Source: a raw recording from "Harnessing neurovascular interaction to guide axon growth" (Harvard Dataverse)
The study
The authors grow capillary-scale microvessels from human brain endothelial cells (hCMEC/D3, unlabelled) and GFP-labelled human brain vascular pericytes in a collagen/hyaluronan hydrogel inside a microfluidic device, for use in spinal cord repair. No neurons or axons are described in this assay.

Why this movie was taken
It is one of many fields recorded for a barrier assay in which 4-kDa FITC-dextran is perfused through the gel, outside the vessels, with or without thrombin. The file name indicates a gel grown without flow, perfused at 1 µL/min; no thrombin is named. Day 5 of culture, per the paper. Several stage positions were imaged per device, so a field need not contain a lumen. Grey is 488 nm fluorescence: GFP (bright cells) and dextran (diffuse) share the channel; cells or lumens that exclude dye look dark. Single confocal plane, 61 frames, 60 s apart, 0 to 60 min; 0.82 µm per pixel. Time 0 is frame 1; when perfusion began is unrecorded. Images are smoothed and shrunk, with one fixed contrast (gamma 0.7), and not registered, so gel or focus drift can move cells or take them out of the plane. An abrupt view change at frame 57 is inferred to be a sample or focus shift; horizontal seams are imaging artefacts.

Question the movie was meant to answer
How does dextran fluorescence change over time in the gel, and does dye enter any vessel lumens in the field?

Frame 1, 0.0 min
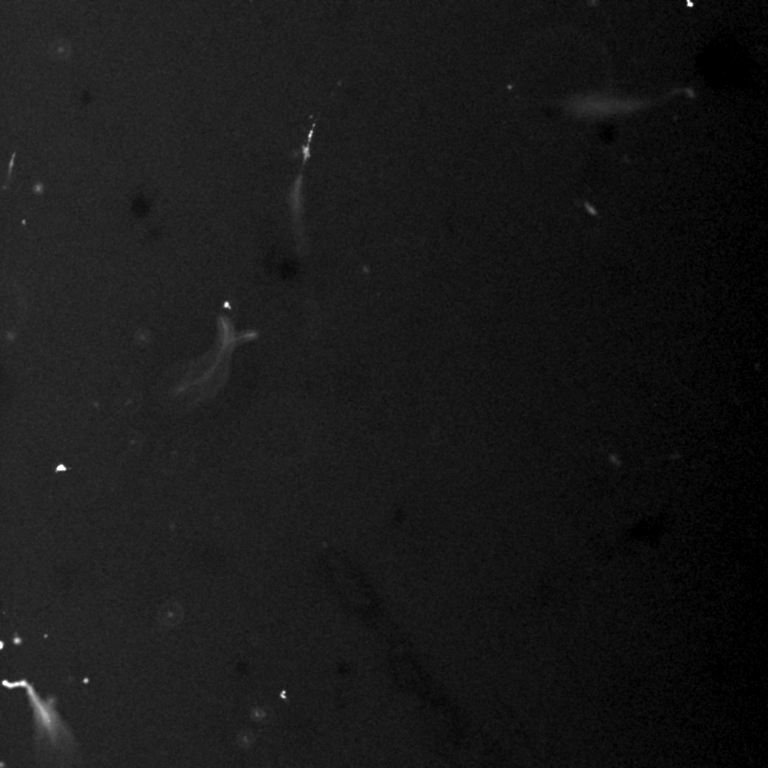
Human brain endothelial cells and pericytes share a collagen/hyaluronan gel here. Endothelial cells can line up into cords and hollow out a lumen, sealing it with tight and adherens junctions, while pericytes settle along the outside and help stabilise the wall. The assay challenges that barrier from outside: 4-kDa FITC-dextran, only a few nanometres across, should spread easily through the hydrated mesh, so a sealed lumen would stay darker than the gel around it and a leaky one would fill.

Some dextran has probably already reached the gel. The matrix glows faintly on the side holding most of the pericytes and is about seven times dimmer on the other, as expected of an early gradient, although uneven illumination or gel autofluorescence could contribute. GFP marks a few scattered pericytes, spindle-shaped or branched with thin processes. None clearly wraps a vessel, though one faint spindle sends a thin process toward a large dark mass in the dim gel. The compact bright specks may be cell fragments or dye aggregates. Rounded dark spots are probably unlabelled cell bodies excluding dye. One oblique dark band, roughly 200 µm or more long, is the best vessel candidate. Its upper end already holds a slightly paler core between darker borders, but a single plane cannot separate an open lumen from a loop of endothelial cells. In the dimmest gel, exclusion cannot yet be judged.

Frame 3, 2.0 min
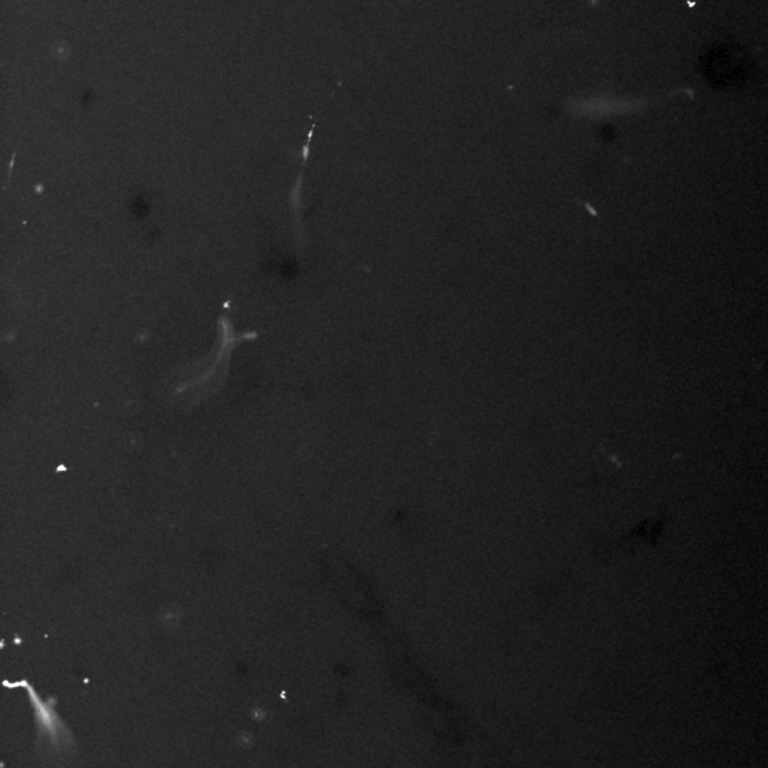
Dextran is moving further into the gel. Over two steady one-minute steps the matrix brightens by about 60% overall, proportionally most on the side that began nearly black, so the gradient flattens from about sevenfold to threefold. Fixed uneven illumination would not change this way, which strengthens the earlier reading of a real dye gradient. A 4-kDa dextran typically diffuses only 150 µm or so through water-rich gel in two minutes, so the gain across the field probably reflects a front that had already spread in, perhaps helped by slow interstitial flow.

The added dye now works as a negative stain on the dim side: an angular body with short protrusions and a larger rounded mass stand out against brighter gel, probably unlabelled endothelial cells or clusters that keep dextran out. At the upper end of the oblique band, a core at about 90% of the gel's brightness lies between borders at roughly three-quarters of it. The core is already pale at this stage, so no filling step is seen. The pericytes hold their positions and overall shapes; small changes in their sharpness and brightness probably reflect focus.

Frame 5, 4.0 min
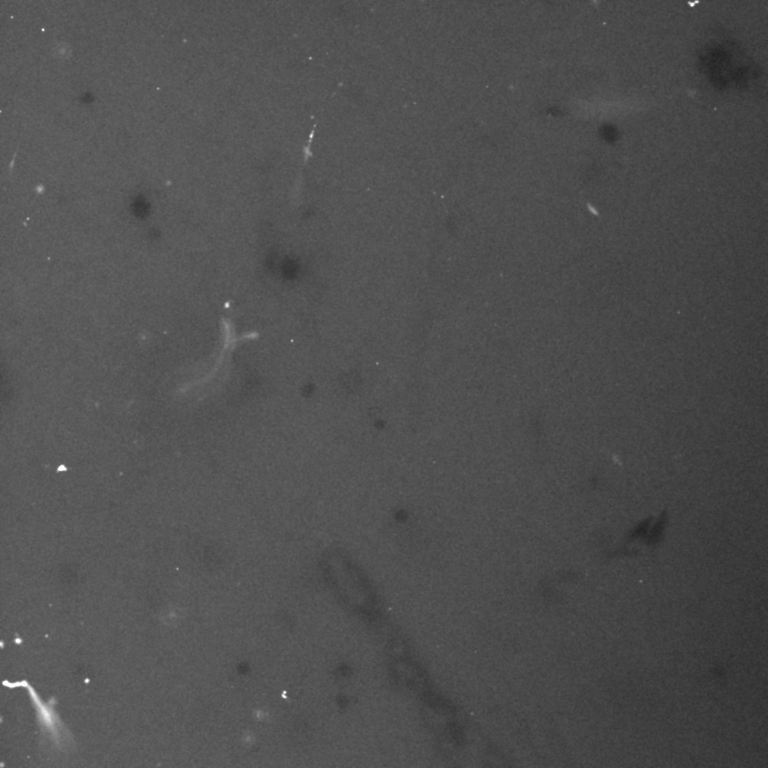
Dextran is loading the gel faster: the matrix gains nearly twice as much from 3 to 4 min as in the minute before, as expected while the source is still arriving and the gel is far from saturation. The side that began nearly black now glows too, though it is still about a third dimmer.

With this stronger negative stain, the oblique band shows thin dark borders around paler, elongated cores. Endothelial cells probably form the borders, keeping dye out of their cytoplasm, and a solid cord becomes less likely in those stretches. The upper core stays just short of the gel, at about 92% of its brightness, the same share as a minute earlier. The cores could be a lumen already holding dextran, through a leaky wall or an open end, or gel between loosely aligned cells; out-of-focus glow could also brighten them.

Isolated unlabelled cells still exclude dye. Pericytes keep their positions, but the soft lower part of the beaded one is now level with the gel. Brighter gel alone would leave its GFP excess intact, so the cell probably excludes dye, drifts from focus, or both. New pinpoint specks may be dye aggregates.

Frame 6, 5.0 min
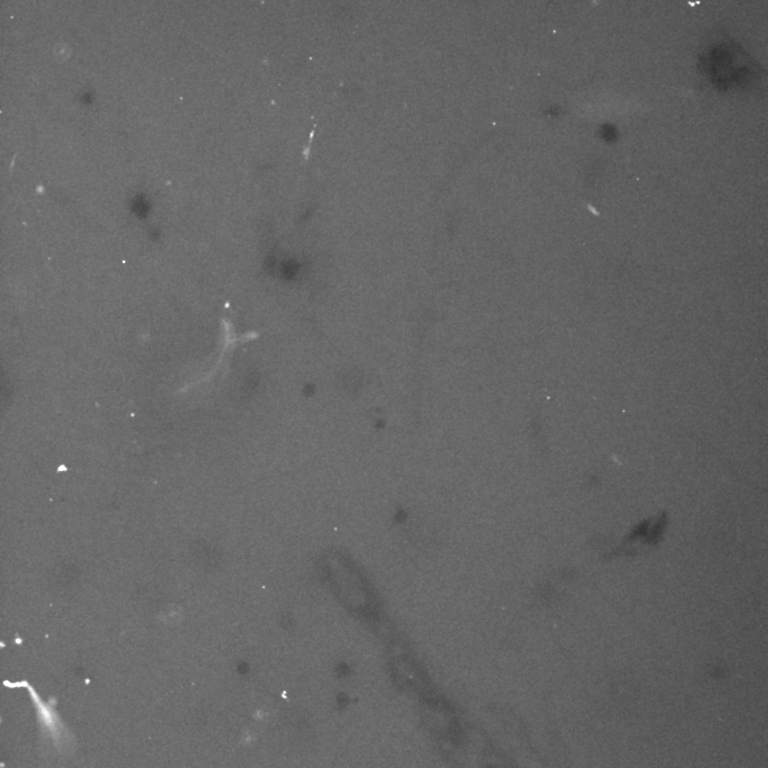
Dextran keeps accumulating in the gel. The matrix brightens by another 40% in this single minute, nearly as large a gain as in the minute before. The side that began nearly black catches up but remains about a quarter dimmer. Supply is clearly still outpacing any approach to equilibrium.

The upper core of the oblique band brightens in step with the gel, holding at just over 90% of it, while the thin borders stay darker. This shows no lag, as free exchange through a leak or open end, or gel between the cells, would give. It is weak evidence of a leak, however: the dark interior of the angular unlabelled cell also brightens by more than half, keeping about three-quarters of the gel's level, and intact cells should not fill with dextran. Glow from above and below the plane is therefore large enough to mimic filling. Fainter dark lines now continue beyond the band's lower end, probably more endothelial borders revealed by the added dye.

The beaded pericyte's soft part has turned slightly darker than the gel, so darkness no longer singles out endothelial cells. The brighter pericytes hold position. About two-thirds of the pinpoint specks were present a minute earlier, so most are probably particles lodged in the mesh, with some drifting past.

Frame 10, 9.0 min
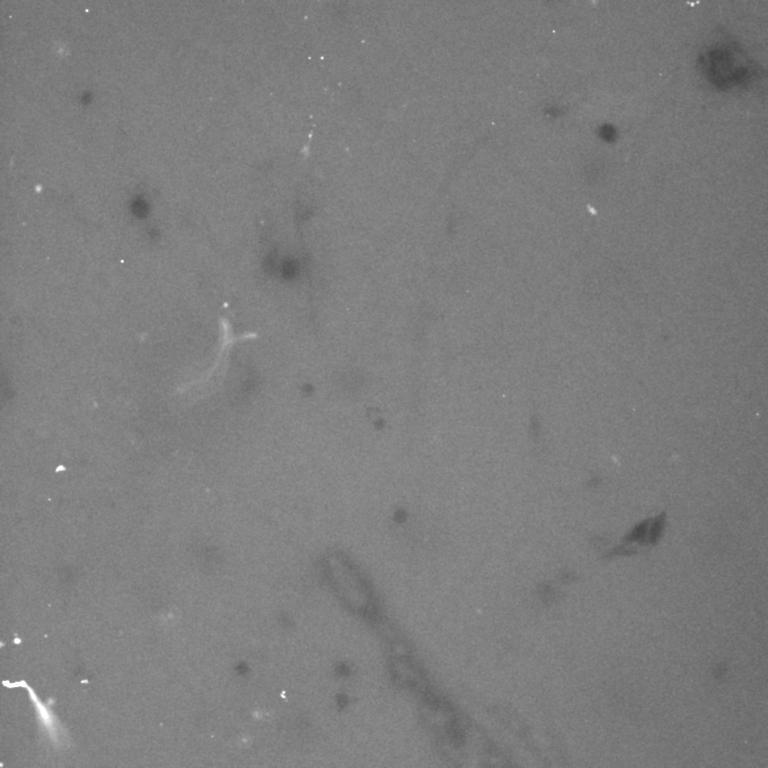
Dextran has nearly evened out across the gel while its overall level keeps rising. The side that began almost black is now only about a tenth dimmer than the other. Loading is slowing: the gain per minute has fallen roughly fourfold since 4 to 5 min, as the gel fills and the gradient driving dye inward shrinks, but supply still exceeds loss.

In the oblique band, the pale core at the upper end is ringed by a dark border that closes in a blunt tip, more like a tube end or a loop of endothelial cells than parallel loose cells. The borders lie about 20 µm apart. Without a barrier, 4-kDa dextran would cross so narrow a core in seconds, so one-minute frames would show no lag. The core holds at about 92% of the gel, which fits a leaky or open structure, but out-of-focus glow can produce the same steady share.

The angular unlabelled body now shows a pale cleft, so it is probably two adjacent cells or lobes. Its darkness shows that their membranes still exclude dye. Where the beaded pericyte's soft part shone at first, the same line is now darker than the gel. The dark threads here are therefore not all endothelial: this one is probably the dye-excluding pericyte itself, perhaps with an unlabelled neighbour beyond the plane. The branched pericyte stays put.

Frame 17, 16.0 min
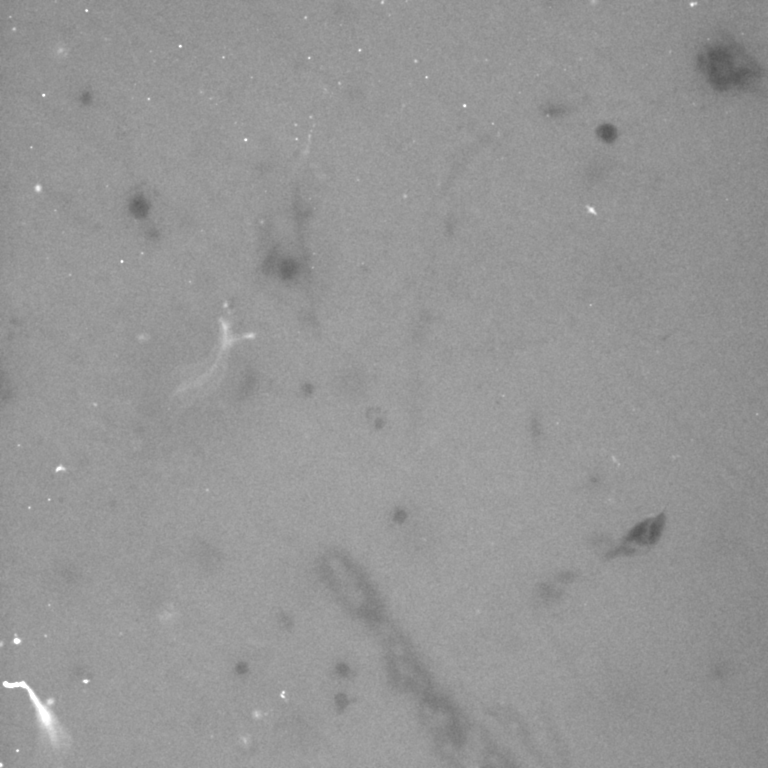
Dextran keeps loading the gel, with the matrix nearly 30% brighter over these seven minutes. The gains shrink slowly from minute to minute, but there is no plateau by 16 min. The early gradient has almost gone; the slight shading left, with dimmer edges, could be uneven illumination as much as dye. With the gel nearly uniform, delivery from the source probably sets the pace more than spread across this field.

In the oblique band, the pale core at the blunt end stays at about nine-tenths of the gel's brightness, with its endothelial border darker. Seven more minutes of rising dye leave this share unchanged, so there is neither delayed filling nor growing exclusion. A single plane still cannot separate a leaky or open lumen from out-of-focus glow.

The paired unlabelled cells keep their shape and dark interiors, so their membranes remain intact to dextran. Borders beyond the band's lower end show more clearly, probably through stronger negative staining with slight focus drift rather than growth. In the upper gel, the faint spindle-shaped pericyte has sunk into the glow of the dye, and the beaded one's soft part is about 14% darker than its surroundings. Weakly GFP-bright pericytes can therefore pass for unlabelled cells. The branched pericyte holds its position and shape.

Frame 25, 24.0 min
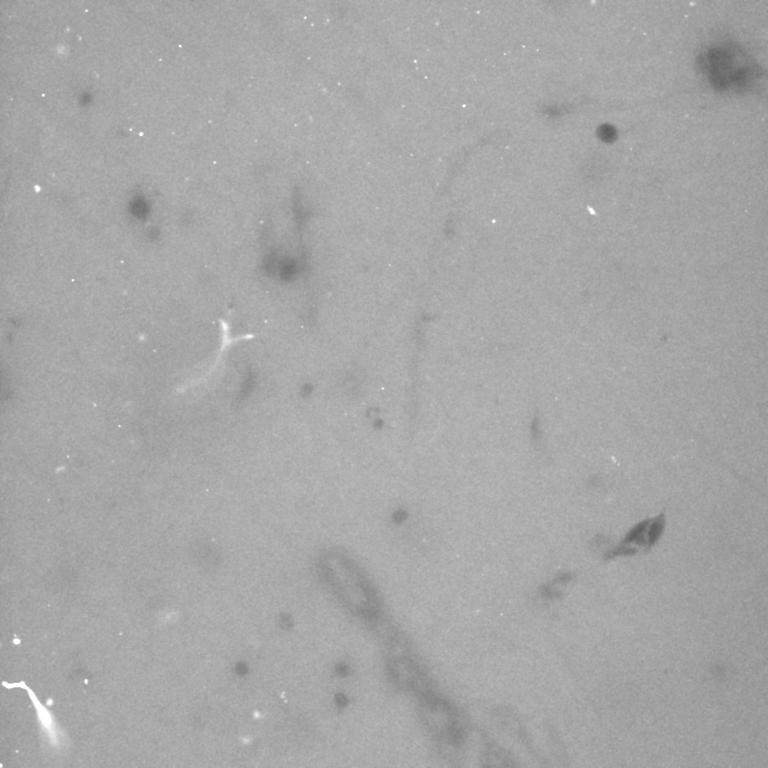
Dextran is still accumulating in the gel. The matrix brightens by about 17%, almost evenly, over these eight minutes, with no plateau, so slow delivery rather than spread across the field probably still limits loading.

The pale core at the band's blunt end rises with the gel, staying at about nine-tenths of it, and its endothelial border stays darker. No delayed filling appears, so if this is a lumen, dye was already exchanging freely; out-of-focus glow remains possible.

The gel is probably drifting slowly through the focal plane. The small GFP-bright fragment near the left edge fades steeply from about 20 min, a fine bright strand in the upper gel disappears, and the branched pericyte's trailing process narrows from a diffuse double streak toward a single line without the cell moving. The same drift probably sharpens the long curved thread, so that is not evidence of growth. A fine dark line now joins a small dark body to the large rounded mass. It follows the body and process of the spindle-shaped pericyte that glowed there at the start, so it is probably that pericyte excluding dye, its weak GFP now outshone, rather than a new endothelial process. The paired unlabelled cells still exclude dye, with their pale clefts now clearer.

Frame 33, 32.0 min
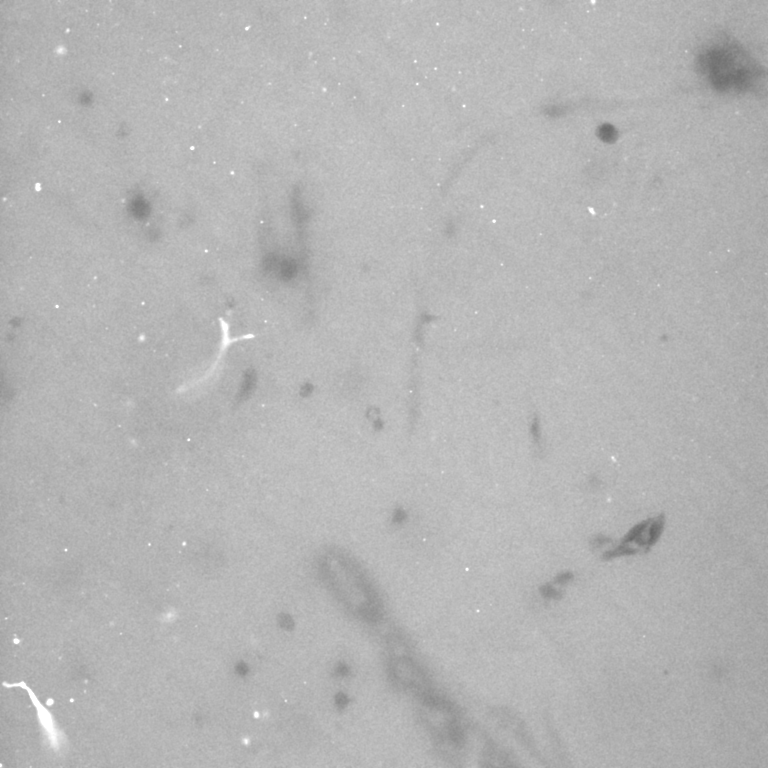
Dextran is still slowly loading the gel. The matrix brightens by about 12%, almost uniformly, over these eight minutes, with no plateau, so its spread across the field no longer seems limiting and supply probably sets the pace.

The pale core at the band's blunt end rises with the gel, as does a second ringed core further down. Both stay about a tenth dimmer than the gel, and their endothelial borders stay darker still. Neither shows delayed filling or growing exclusion, so nothing here points to a sealed lumen. Free exchange, gel enclosed by cells, or out-of-focus glow remain possible.

The GFP-bright fragment near the left edge, already much weakened, is lost by about 32 min, while the branched pericyte brightens and sharpens. Bleaching should dim them all, so slow focal drift fits better. It probably also explains the altered clefts in the paired unlabelled cells and helps the thread toward the large mass to stand out, along the line where the spindle-shaped pericyte lay. The paired cells keep their outline and dark interiors, so they still exclude dye, and the pericytes show no migration.

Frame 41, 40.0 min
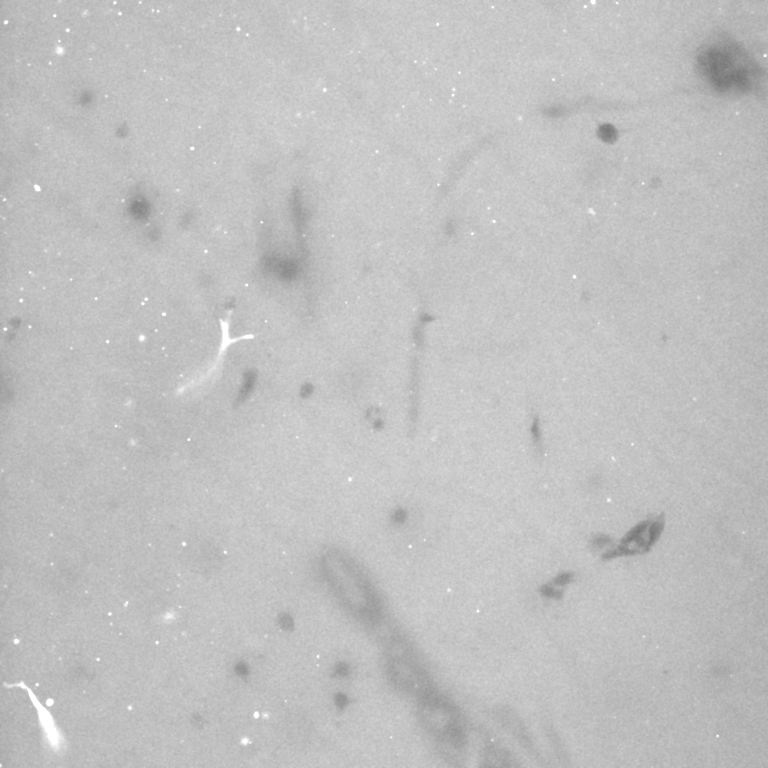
Dextran still enters the gel slightly faster than it leaves. The matrix gains about 9%, almost evenly, over these eight minutes. Each minute adds a little less than before, but there is no plateau yet.

The pale core at the band's blunt end stays at just under nine-tenths of the gel inside its darker endothelial border, so this stretch still shows neither delayed filling nor growing exclusion. The ringed cores further down also keep almost the same share of the gel's brightness, with slightly softer edges, so nothing has closed or filled there. Other structures change focus: the vertical thread and the small cell pair below the angular cells become clearer, while a GFP-bright fragment at the upper right loses nearly half its signal. Slow drift through the focal plane explains these together.

The angular cells keep dark interiors, so they still exclude dye. Neither bright pericyte migrates. Pinpoint specks become roughly a third more numerous, and about half persist from one minute to the next. Many are therefore probably aggregates or debris caught in the mesh as fluid seeps through, with others passing by.

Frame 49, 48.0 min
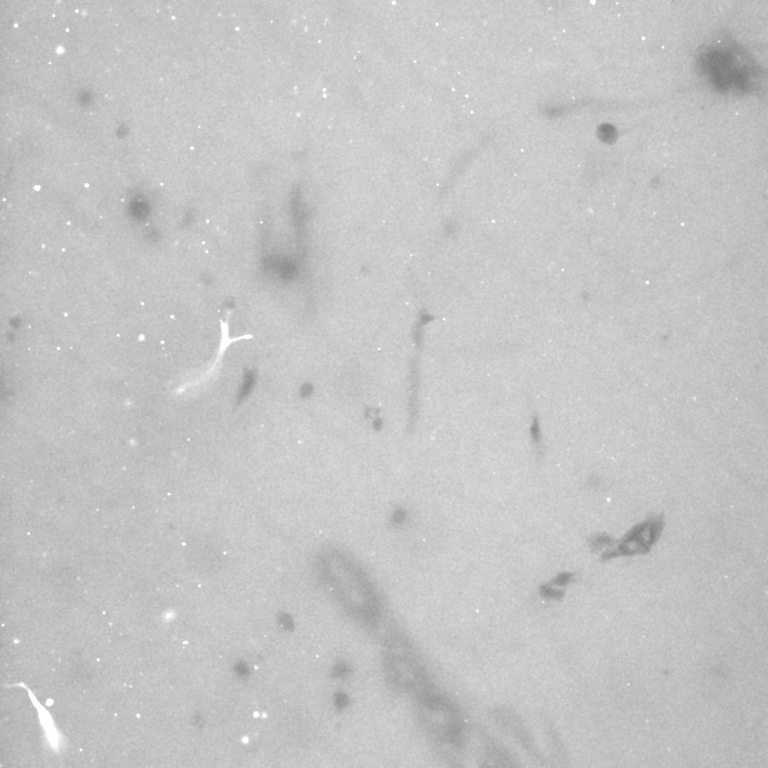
The gel stops gaining dextran during this interval. The matrix rises by only about 3%, nearly all of it before 46 min, and then levels off. Supply and loss may have come into balance, or delivery may have tailed off. A neighbouring field of the same device levels at about the same time, so the cause is probably device-wide rather than local to these cells.

The pale core at the band's blunt end keeps its share of the gel's brightness, and its endothelial border remains darker. Nothing suggests a lumen filling late or being progressively cleared of dye. The angular cells and the pair below them also remain dark after 48 minutes in dye, so their membranes still hold. Endothelial cells can take up dextran by endocytosis, but any uptake here is too small to see.

Pericytes neither migrate nor extend new processes. The branched cell's trailing process becomes slightly brighter and no broader while the upper-right GFP fragment fades further, consistent with continuing focal drift. Over half of the specks stay fixed from one minute to the next, so most are probably debris or dye aggregates lodged in the mesh, while others pass.

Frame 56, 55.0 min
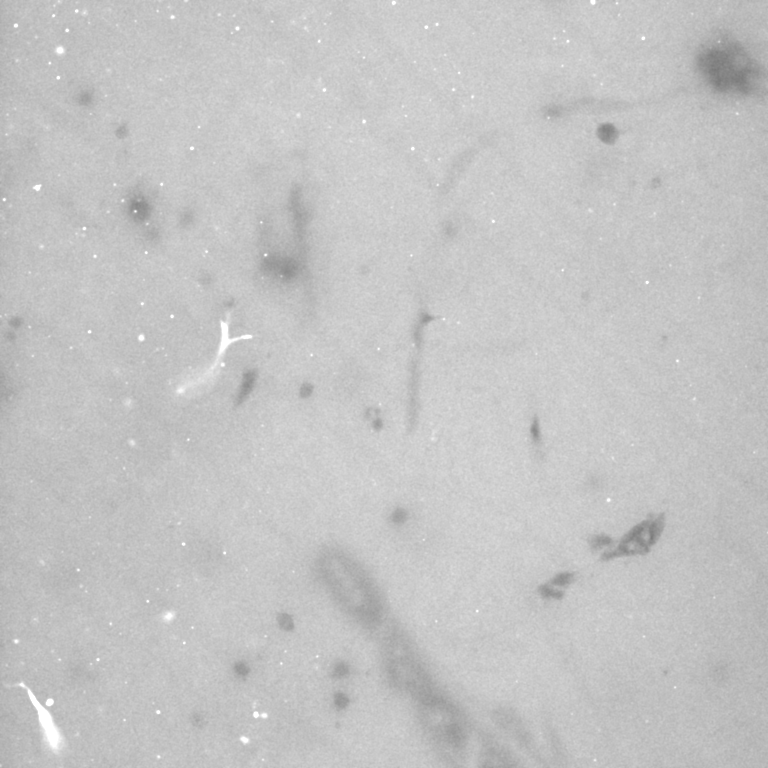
Dextran in the gel holds steady. Over these seven minutes the matrix stays within about 1% of the same brightness and does not rise. Influx and loss are probably balanced, or delivery has stopped with little washing out; the movie cannot separate these.

The pale core at the band's blunt end remains just under nine-tenths as bright as the gel inside its darker endothelial border. This late value adds little about permeability: at steady state, even a slow leak would have had time to equalise. Early loading is the more telling phase, and there the core showed no visible lag. But dark cell interiors kept step with the gel too, so out-of-focus glow could account for both.

The angular cells and the pair below them still exclude dye, so their membranes remain intact to dextran. Their pale openings change slightly in shape while the branched pericyte's trailing process looks the same, as little or slow focal drift would produce. Neither bright pericyte visibly migrates. Specks no longer become more numerous, and about 60% stay lodged in place from one minute to the next.

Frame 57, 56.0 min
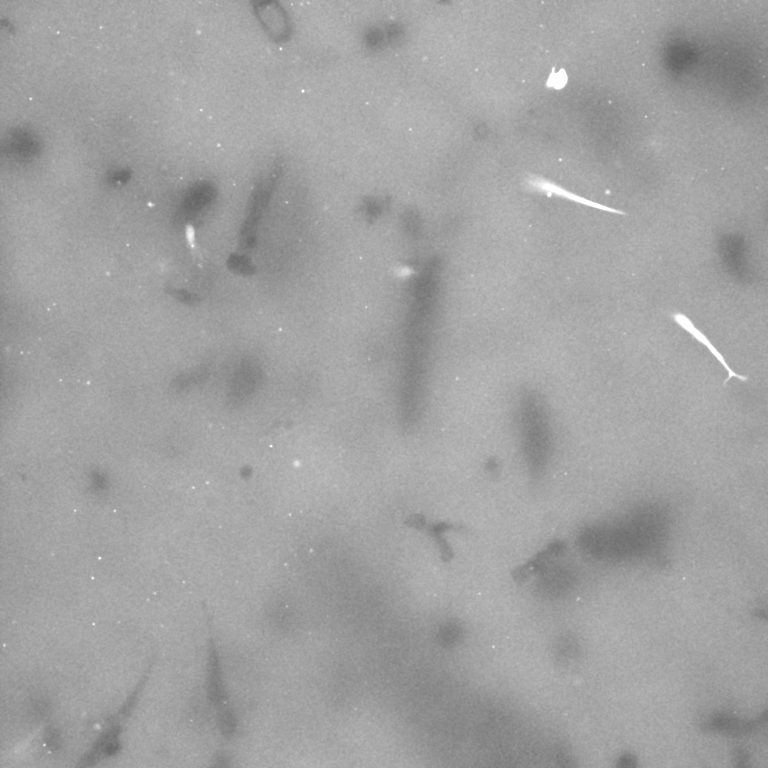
The cells have not rearranged. The focal plane has jumped to another depth of the gel, bringing a different set of cells into view. The angular cells, the vertical thread and the large mass keep their lateral positions to within a few micrometres but blur into broad shadows, while both pericytes vanish and other GFP-bright cells appear sharply. Migration cannot do this in one minute, and a neighbouring field of the same device jumps at the same moment.

The matrix is about a quarter dimmer, but this says little about dextran: dye would hardly clear a whole field at once, and depth alone can change the signal. Loading measurements should stop at 55 min.

The new plane holds spindle-shaped, branched and rounded dark cells that exclude dye, probably mostly endothelial, so cells spread through the gel's depth. A small dark ring at the upper edge encloses a core about 13% dimmer than the gel, though clearly brighter than its border. It holds dye, out-of-focus glow, or both; without its loading history, it cannot be called a leaky lumen. The oblique band is now only a wide shadow. Structures outside the plane clearly affect local brightness, which strengthens the caveat that out-of-focus glow could have filled its pale cores.

